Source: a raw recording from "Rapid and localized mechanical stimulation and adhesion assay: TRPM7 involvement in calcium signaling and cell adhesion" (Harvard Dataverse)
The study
The authors vibrate a soft gel beside cultured human umbilical vein endothelial cells (HUVECs) with a glass probe, image intracellular calcium, and compare gel coatings and, in another series, TRPM7 siRNA with non-targeting siRNA.

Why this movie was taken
It is one of many single-field recordings collected to compare conditions, not chosen for what it shows. It belongs to the coating series: date 2011-04-30, dish 1, cell 2, fully fibronectin-coated control gel (20 kPa polyacrylamide), no siRNA, 37 C. Left: DIC. Right: same field, YPet/ECFP ratio of the Cameleon calcium sensor (higher = more calcium), log colour scale from blue (1.5 or less) through cyan (2.0), green (2.7) and yellow (3.7) to red (5 or more). Brightness follows sensor fluorescence; colour in dim areas is unreliable. 40x widefield; pixel size not recorded (about 0.4 µm, inferred). There are 37 unevenly spaced frames over 835 s: every 30 s to 210 s, then from 279 s at about 10 s intervals, and every 30 s after 415 s. The stimulus (about 207 Hz, probe about 6 µm from the cell edge) was logged between frames 8 and 9, while imaging was paused. The vibration is not filmed and the probe position is not logged. Channels were smoothed and background-subtracted; no bleach or drift correction.

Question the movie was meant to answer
Does the calcium ratio in the cell differ before and after the vibration, and if so, when and where?

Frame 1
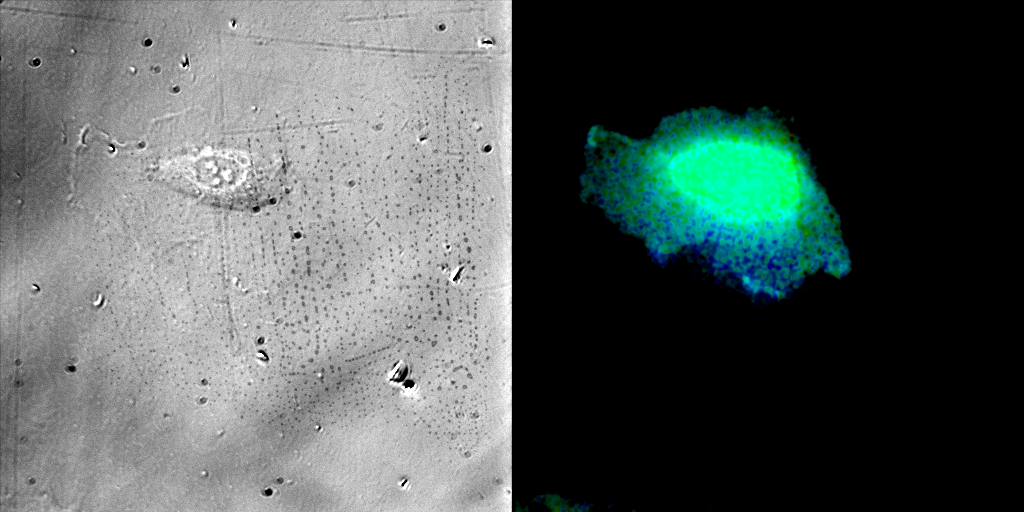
A single endothelial cell is spread on a soft fibronectin-coated gel, which it grips through integrins linked to its contractile actin cytoskeleton. In DIC, the nucleus with its prominent nucleoli sits in a thick, granular cell body. The sensor reveals a much wider, thin lamella that DIC barely resolves, with an irregular margin and a few corner-like extensions, as expected of a well-attached cell.

Endothelial cells normally keep cytosolic calcium near 100 nM, as pumps move it out of the cell and into the endoplasmic reticulum against steep gradients. Opening plasma-membrane channels or releasing the store can therefore raise it within seconds. Cameleon reports this because calcium-bound calmodulin folds the sensor and increases energy transfer from ECFP to YPet. The experiment asks whether gel vibration, probably transmitted through adhesions to stretch-sensitive channels such as TRPM7, triggers such a rise.

Before stimulation, the cell body has a fairly uniform ratio of roughly 2.2 to 2.4, with no local hotspot or wave, consistent with rest, although one frame cannot establish a stable baseline. The lamella's speckled, partly lower values come from little sensor in thin cytoplasm, so they are not evidence of calcium microdomains.

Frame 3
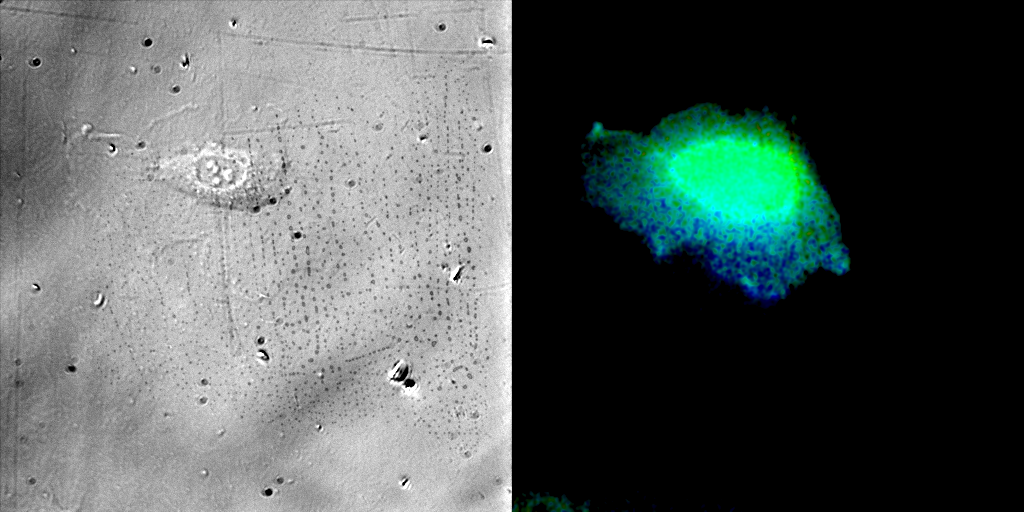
The resting cell is remodelling its edge while its calcium stays near baseline. The upper corner of the lamella, on the side the cell body tapers toward, draws in from a broad lobe to a small, compact tip. The DIC shows the same change, as a curved, fold-like edge becomes a rounded knob on a thin, straight strand; the change is under way by 23 s and complete by 46 s. Local actin turnover with myosin pulling, or a ruffle folding back, could each do this; neither is visible directly. The body and nucleus stay in place on the gel, so this is local remodelling rather than migration.

The body's ratio remains about 2.1 to 2.4, with no wave or transient, so a basal balance of leak and pumping still fits. A gentle gradient has become clearer across the body, from about 2.2 next to the wide lower lamella to 2.4 on the opposite, upper side. Slight misalignment of the two sensor channels could produce it, so it is not evidence of local calcium entry.

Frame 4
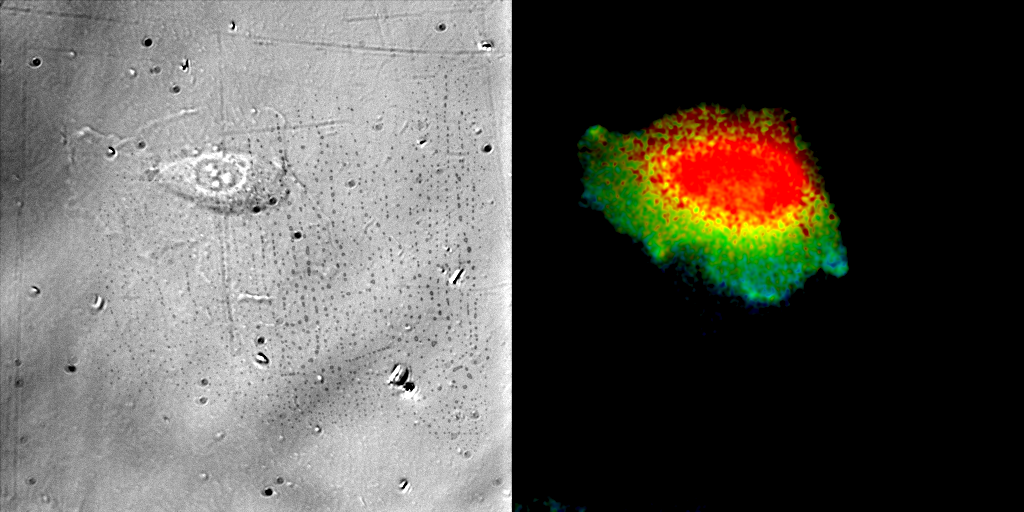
The cell has launched a large calcium rise before any logged vibration: this is frame 4, and stimulation falls between frames 8 and 9. The body's sensor ratio climbs from about 2.1–2.4 to about 4.8, with only a third of it at the scale's ceiling. The rise weakens outward: the lamella bordering the body's upper side reaches about 4.5, most of the rest about 2.5–3.5, and the lower corner of the far margin barely responds, at about 2.1 from 1.9. The signal is therefore strongest in and above the body, but one interval (about 30 s by the acquisition schedule) is too long to tell a spreading rise from one already clearing at the edges. The pattern also resembles the earlier gradient, so it does not locate a source.

A spontaneous transient, with IP3-receptor release from the endoplasmic reticulum and some plasma-membrane entry, is a probable explanation; another cell of this series on the same coating also fires locally before its stimulus. An unrecorded disturbance such as probe positioning remains possible, since the whole gel shifts by about 1 µm in the same interval.

The lamella is also remodelling: its upper knob opens into a wavy fold, a ridge appears at the lower tip, and a fine ridge appears along the far margin. Calcium-driven actomyosin contraction could contribute, but edge remodelling preceded the rise.

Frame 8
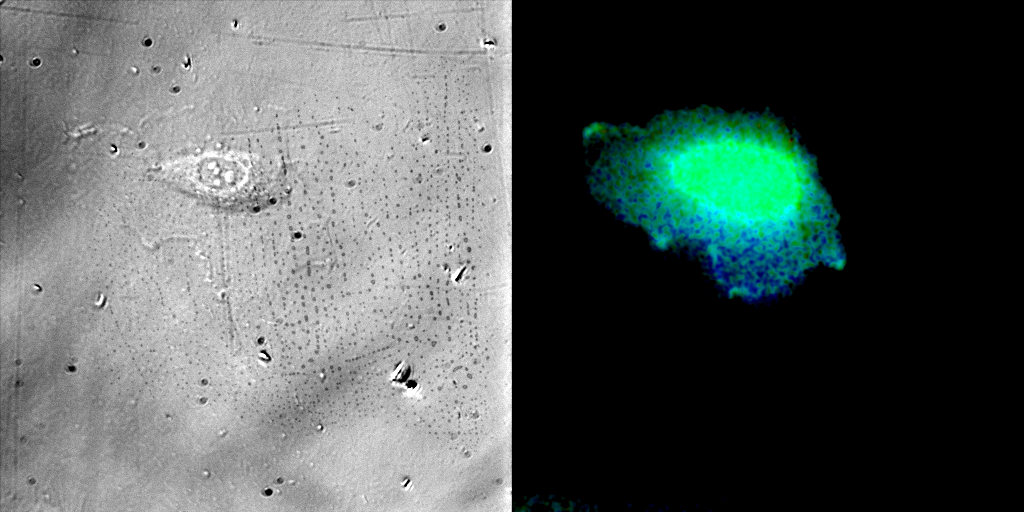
The cell has cleared its calcium load and returned to rest. By the frame after the peak (about 30 s on the acquisition schedule), the body's ratio has dropped from near the ceiling to about 2.2, and the lamella has fallen with it. SERCA pumps refilling the endoplasmic reticulum and plasma-membrane pumps expelling calcium probably did this, once release and entry had shut off. So the rise was a brief transient rather than sustained entry, although with only one elevated frame an acquisition fault cannot be fully excluded.

The body then creeps up by only about 3%, to 2.3, with no second transient. This last frame before the logged vibration gives a usable baseline, but any later spike must be judged against a cell that can apparently fire unprompted.

Edge remodelling outlasts the transient: the upper fold condenses into a compact ruffle, the ridge at the lower tip fades, and a fold sharpens along the lower lamella's concave margin. The lamella is also slowly retracting there and at the lower corner of the far margin, each drawn in by roughly 2–3 µm relative to the gel since the transient. Sustained high calcium is therefore not needed for remodelling. The body stays put.

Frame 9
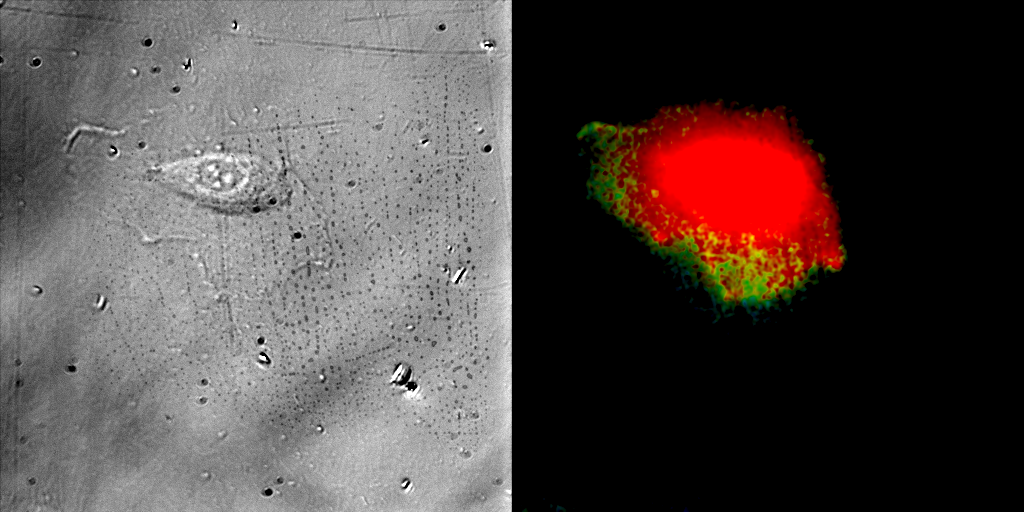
The cell now carries a second, larger calcium load, in the first frame after the logged vibration. The body's sensor ratio jumps from about 2.3 to the ceiling of 5 or more throughout, the upper and far-side lamella reaches the ceiling too, and the lower and tapered-side lamella climbs to about 3–4.5. In the same group's earlier gel-vibration work on HUVECs, such global rises needed external calcium and were cut by blocking stretch-activated channels, store filling or phospholipase C (PMC3203865). Stretch-gated entry amplified by store release therefore fits here; TRPM7 is one candidate channel. The cell also fired before stimulation, so coincidence is not excluded.

The earlier rise left two-thirds of the body below the ceiling and the far margin's lower corner almost unmoved at about 2.1; that corner now reads about 4.7. The recorded load is thus larger and wider, although each true peak may lie between frames.

The schedule puts about 69 s between these frames, so the onset is unseen. The pattern resembles the baseline gradient and does not locate the entry site.

The edge is remodelling: the upper ruffle unfolds into a longer, angular ridge, and the fine ridge along the lamella's far margin sharpens and lengthens toward the body. Calcium-driven contraction or the vibration itself could contribute. The body stays attached in place.

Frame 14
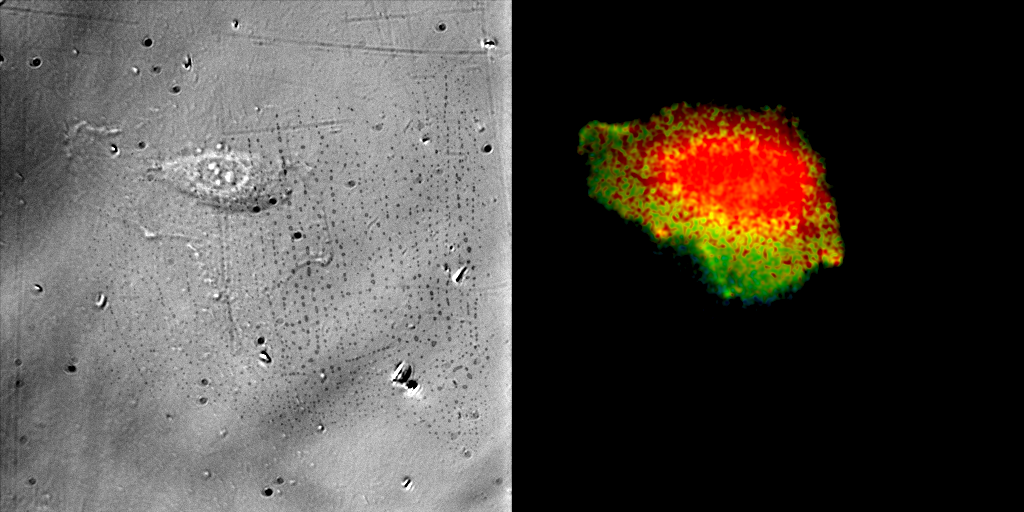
The cell is slowly clearing its post-vibration calcium load, after a last local rise. In the first frame of this interval, calcium was still climbing in the tapered-side lamella, including its upper corner, which reached the scale's ceiling. The lamella then declines steadily, ending around 3.4–4 on the tapered side and 2.7–3.5 below. The body stays at the ceiling at first, begins to come off it in small patches over the next frames, and by the last is mostly just below it, at a mottled 4.4–5 or more.

By the acquisition schedule this spans about 50 s, whereas the earlier transient was gone within about 30 s. Continued entry or repeated store release, opposed by SERCA and plasma-membrane pumps, would probably explain this; a larger load alone could also. The body's apparent lag partly reflects saturation, so it does not prove slower clearance there.

Meanwhile the upper ruffle shortens into wavy fragments and the far-margin ridge fades. Most of the sensor-filled footprint holds, while the concave lower margin draws in by 1–2 µm: ruffles are flattening, with only slight retraction.

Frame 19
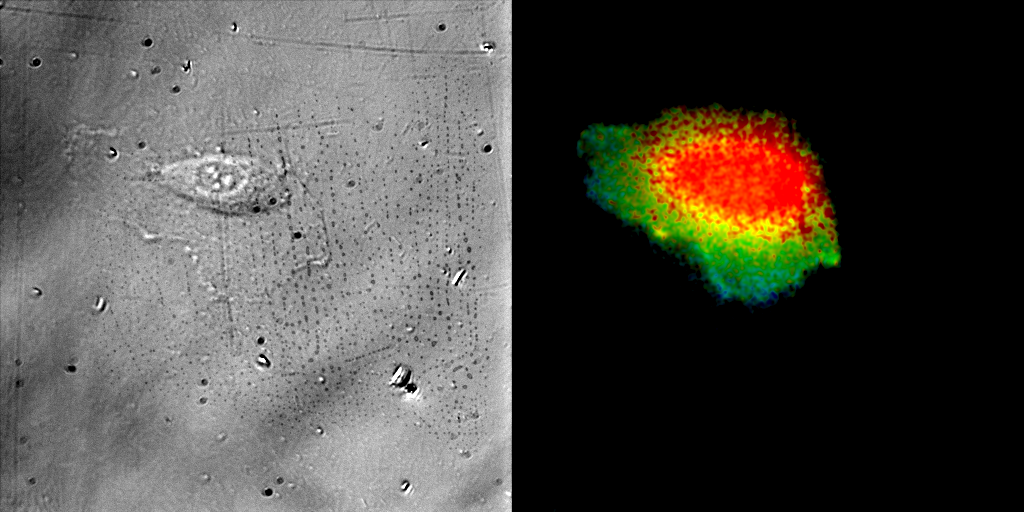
The cell is clearing calcium from its thin lamella while its body stays heavily loaded. The tapered side falls from about 3.4–4 to 2.4–3.3, the upper corner and lower lamella to about 2–2.8, with much of the drop early in this interval. The body levels off near 4.7–4.8, just under the scale's ceiling, so its dip at 302 s was not the start of a sustained recovery.

By the acquisition schedule, the body has now stayed high for about 100 s, far longer than before vibration. Continued entry or store release probably offsets pumping there. The thin lamella, with more membrane per volume, could simply clear faster. Only about a fifth of the body is still at the ceiling, so this levelling-off is real, though a nearly saturated sensor responds weakly and dim edges exaggerate contrast.

The upper ruffle fades further, while fine ridges sharpen along the far margin and its lower corner. Actomyosin tightening could do this, though a small focus change might contribute. The lower corner has drawn in by about 1 µm more, and the rest of the footprint holds, so high calcium has not triggered a large retraction.

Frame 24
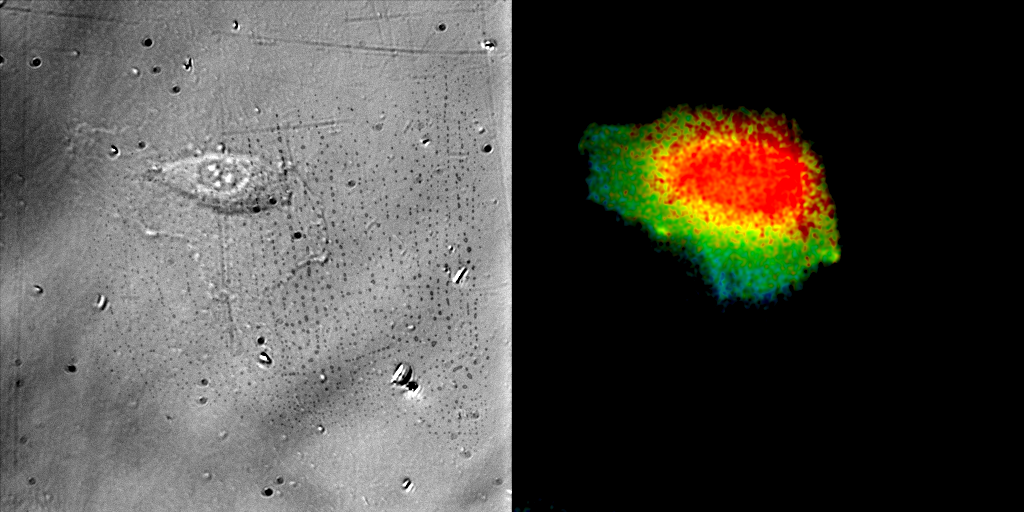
The cell is holding a high calcium plateau. The body's sensor ratio stays at about 4.6–4.75, while the outer tapered-side and lower lamella sit near 2–2.8. The lamella's decline has slowed to a creep, and small shifts in the high region's outline are no larger than frame-to-frame flicker. By the acquisition schedule, the body has been elevated for roughly 165 s since imaging resumed.

Calcium diffuses and is buffered, so a real difference this lasting would need continued supply near the body and effective removal in the lamella. Store-operated entry, which endothelial cells switch on through STIM1 and Orai1 when the endoplasmic reticulum is depleted (PMC5316956), could supply it; mechanosensitive entry or impaired pumping could too. Thickness and background subtraction probably exaggerate the contrast, so it does not locate open channels.

The ridge along the far margin persists, and the fold at its lower corner becomes more compact as that corner draws in by a further fraction of a micrometre. Slow local contraction at this site would fit, although myosin is not seen. Elsewhere the footprint holds, so adhesion persists.

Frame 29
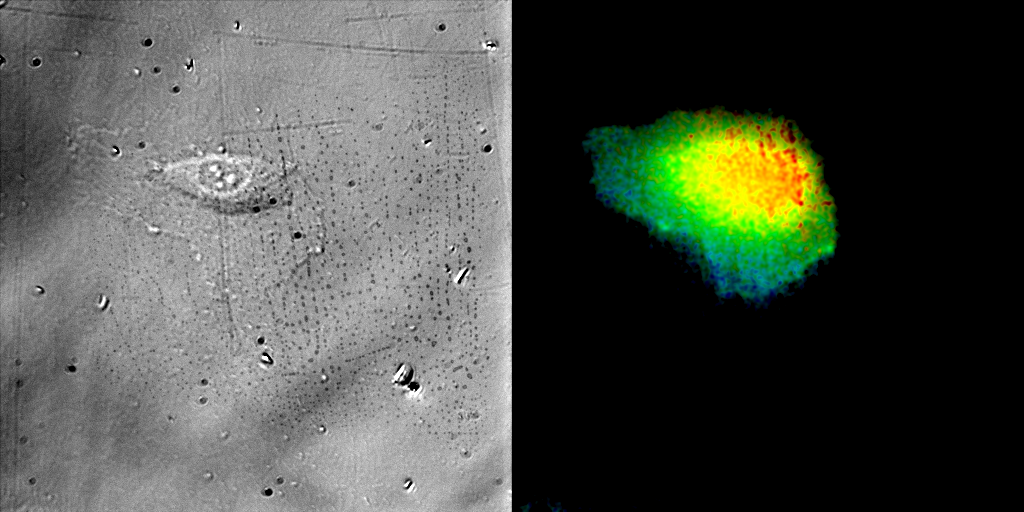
The cell is leaving its calcium plateau, with removal now outpacing supply. The body's sensor ratio falls by a larger step in each frame, from about 4.7 to 3.7. The tapered side leads, at about 3.4, and the far side stays highest, near 4 with patches above it. The lamella falls as well, to about 2.3–2.4 on the tapered and lower sides and about 3 along the upper and far sides, so the supply is waning across the cell rather than in the body alone.

By the acquisition schedule this takes about 150 s. Store-operated or mechanosensitive entry is probably closing as SERCA refills the endoplasmic reticulum; neither is seen directly. A nearly saturated sensor could hide an early fall, so the apparent acceleration need not be a sudden closure. Uncorrected bleaching may contribute. The body remains well above its pre-vibration 2.3, so recovery is incomplete.

The lamella is now clearly retracting at the far margin's lower corner, which draws in by about 4 µm relative to the gel, fastest near the end, while its margin gathers into bright, bead-like folds. The concave lower margin draws in by 1–2 µm. This retraction speeds up while calcium falls, so peak calcium is not what sets its pace; delayed actomyosin contraction or loosening adhesions are possible causes.

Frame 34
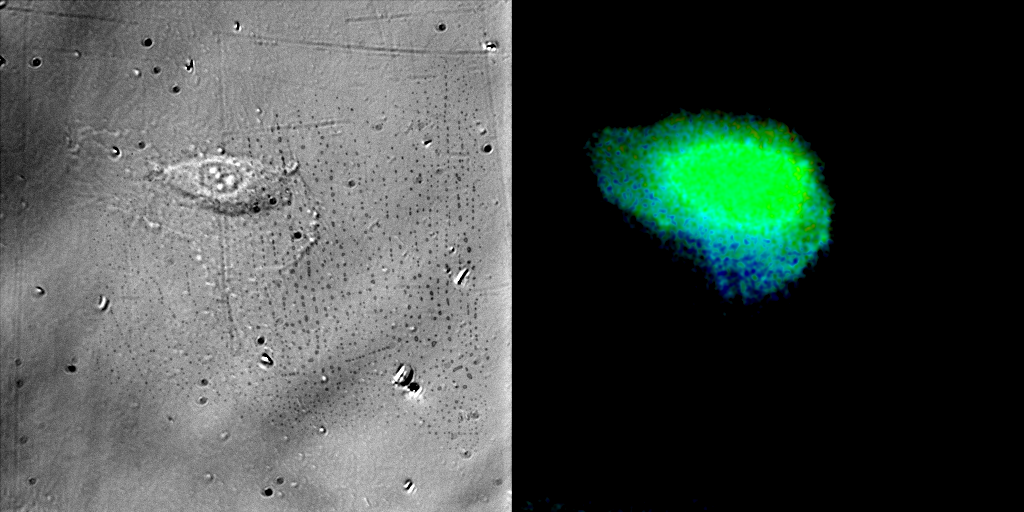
The cell is completing most of its recovery in the body, pumping calcium back toward the pre-vibration level. The body's sensor ratio falls without a rebound from about 3.7 to 2.5, against 2.3 before stimulation, dropping fastest early and then more slowly. The far side stays highest until about 719 s, then nearly evens out. The lower lamella slips to about 1.9–2.0.

With the sensor off its ceiling, this slowing decline fits pumps working on a shrinking calcium excess after entry or release has largely subsided; SERCA and plasma-membrane pumps are the probable agents. By the acquisition schedule it takes about 150 s, far longer than the earlier spontaneous transient. Uncorrected bleaching of YPet could lower the ratio and exaggerate recovery.

The far margin's lower corner keeps retracting throughout, by another 4 µm or so, and the straight ridge there becomes a shorter, curved and beaded edge. The concave lower margin draws in by about 2 µm, and a small knob appears at the body's far end near the close. Most of the footprint remains attached, so the cell is trimming its lamella rather than detaching.

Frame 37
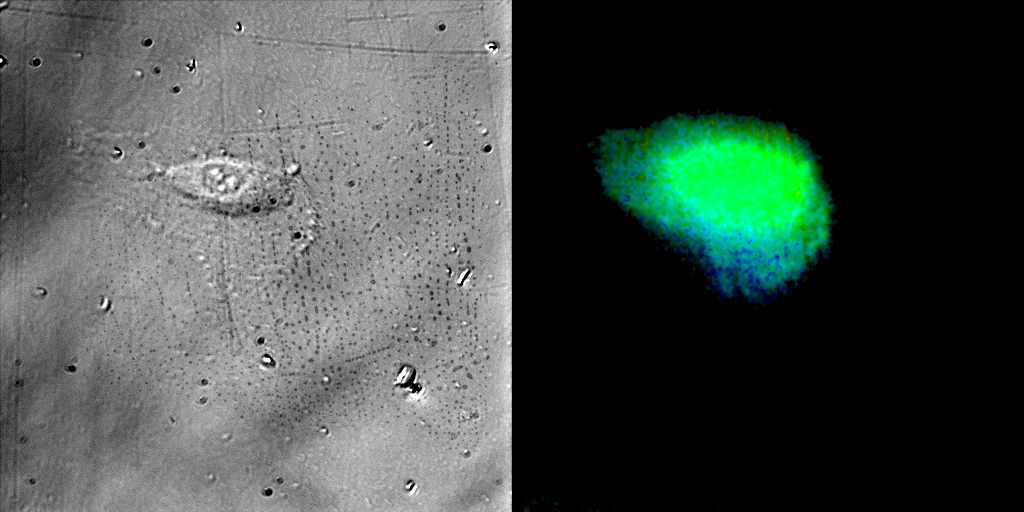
The cell has returned to a steady calcium balance slightly above its pre-vibration level. The body's sensor ratio settles at about 2.5 and holds for the last 60 s by the acquisition schedule, without another spike, so pumping now probably matches the leak. That is about 8% above the 2.3 before vibration, and the lower lamella, near 2.0 against 1.9, is also slightly up. A small residual leak could do this, but so could a slow optical change, because bleaching is uncorrected and the offset is much the same across the cell. A brief rise in the dim upper corner, in one frame, is only noise-level flicker.

The knob at the body's far end persists, slightly rounder, while folds along the lower lamella fade. The far margin's lower corner is now about 10 µm inside its position when imaging resumed, but most of the footprint remains attached.

Calcium therefore does differ after vibration: a cell-wide rise was already present when imaging resumed, and it lasted longest in the body before recovering. The earlier unprompted transient came close to the ceiling in the body but was weaker in the lamella and far briefer, so duration and reach are the stronger contrasts. One cell, with the onset unseen, cannot establish that vibration caused it or that TRPM7 carried it.

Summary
A spread endothelial cell keeps cytosolic calcium low by pumping against leak, while entry channels and the endoplasmic reticulum can raise it within seconds. Label times follow frame number, so schedule times are in brackets.

The body rested at a ratio of about 2.2–2.3, fired an unprompted transient to about 4.8 at 70 s (90 s), and was back to 2.2 one frame later. At 162 s (210 s) it sat at 2.3. When imaging resumed after vibration, at 186 s (279 s), the whole body was at the ceiling of 5 or more and calcium was high across the cell. The outer lamella cleared much of its load by 418 s (375 s), while the body held 4.6–4.8 to 533 s (445 s). It fell to 3.7 by 649 s (595 s) and 2.5 by 765 s (745 s), then held at about 2.5 to 835 s, some 8% above its start. Sustained entry or release, later outpaced by pumps, probably explains this. Edge ruffles flattened, and the far margin's lower corner retracted, slowly at first and fastest during recovery, by roughly 10 µm after imaging resumed, but the cell stayed attached.

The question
Partly. The ratio clearly differs: the body moves from 2.3 in frame 8 (162 s) to 5 or more in frame 9 (186 s), and the lamella rises too. The lamella declines first. The body stays above 3 for about six minutes by the schedule and is near, but slightly above, baseline by 765 s.

The movie does not show when or where the rise began, because imaging was paused, the probe position is unlogged and the body saturates in the first frames. It also cannot establish cause: frame 4 (70 s) shows a nearly as high body ratio without logged stimulation. Duration, and the higher lamellar signal, are what distinguish the second rise. Duration also sets this cell apart from a neighbour in the same dish (cell 8), whose post-vibration rise was nearly gone within about 30 s, so a five-minute response is not typical of the coating. Uncorrected bleaching leaves the exact recovery level uncertain.

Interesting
1. The cell fired before stimulation. This could be spontaneous IP3-receptor release or a response to probe placement. I am fairly sure of the rise, though one frame carries it, and unsure of its cause. The gel shifted by about 1 µm in that interval, but a similar shift late in the movie brought no rise. Unprompted rises also occur elsewhere in the series: a local one before stimulation in another fully coated cell, and a whole-cell one about two minutes after stimulation on a low-fibronectin gel. Sham recordings with and without the probe, imaged faster, would give the spontaneous rate; IP3-receptor inhibition would test the source.

2. Recovery was uneven: lamella first, then the tapered side of the body, with the far side last. Supply may persist near the far side, or the thin lamella may clear faster. The order is moderately certain, but saturation, thickness and channel misalignment could distort it. In earlier gel-vibration work on HUVECs, global rises needed both external calcium and store release (PMC3203865), so either could feed the plateau. A lower-affinity sensor, confocal imaging and calcium removal or store-operated channel blockade during the plateau would test this.

3. Edge retraction was out of step with calcium. The far margin's lower corner was already drawing in before vibration, moved little during the plateau and went fastest as calcium fell; a knob then appeared at the body's far end. Calcium-driven actomyosin could act with a delay, or adhesions could loosen, so the link is weak. Actin and myosin imaging with sham controls, calcium buffering and myosin inhibition would test it.

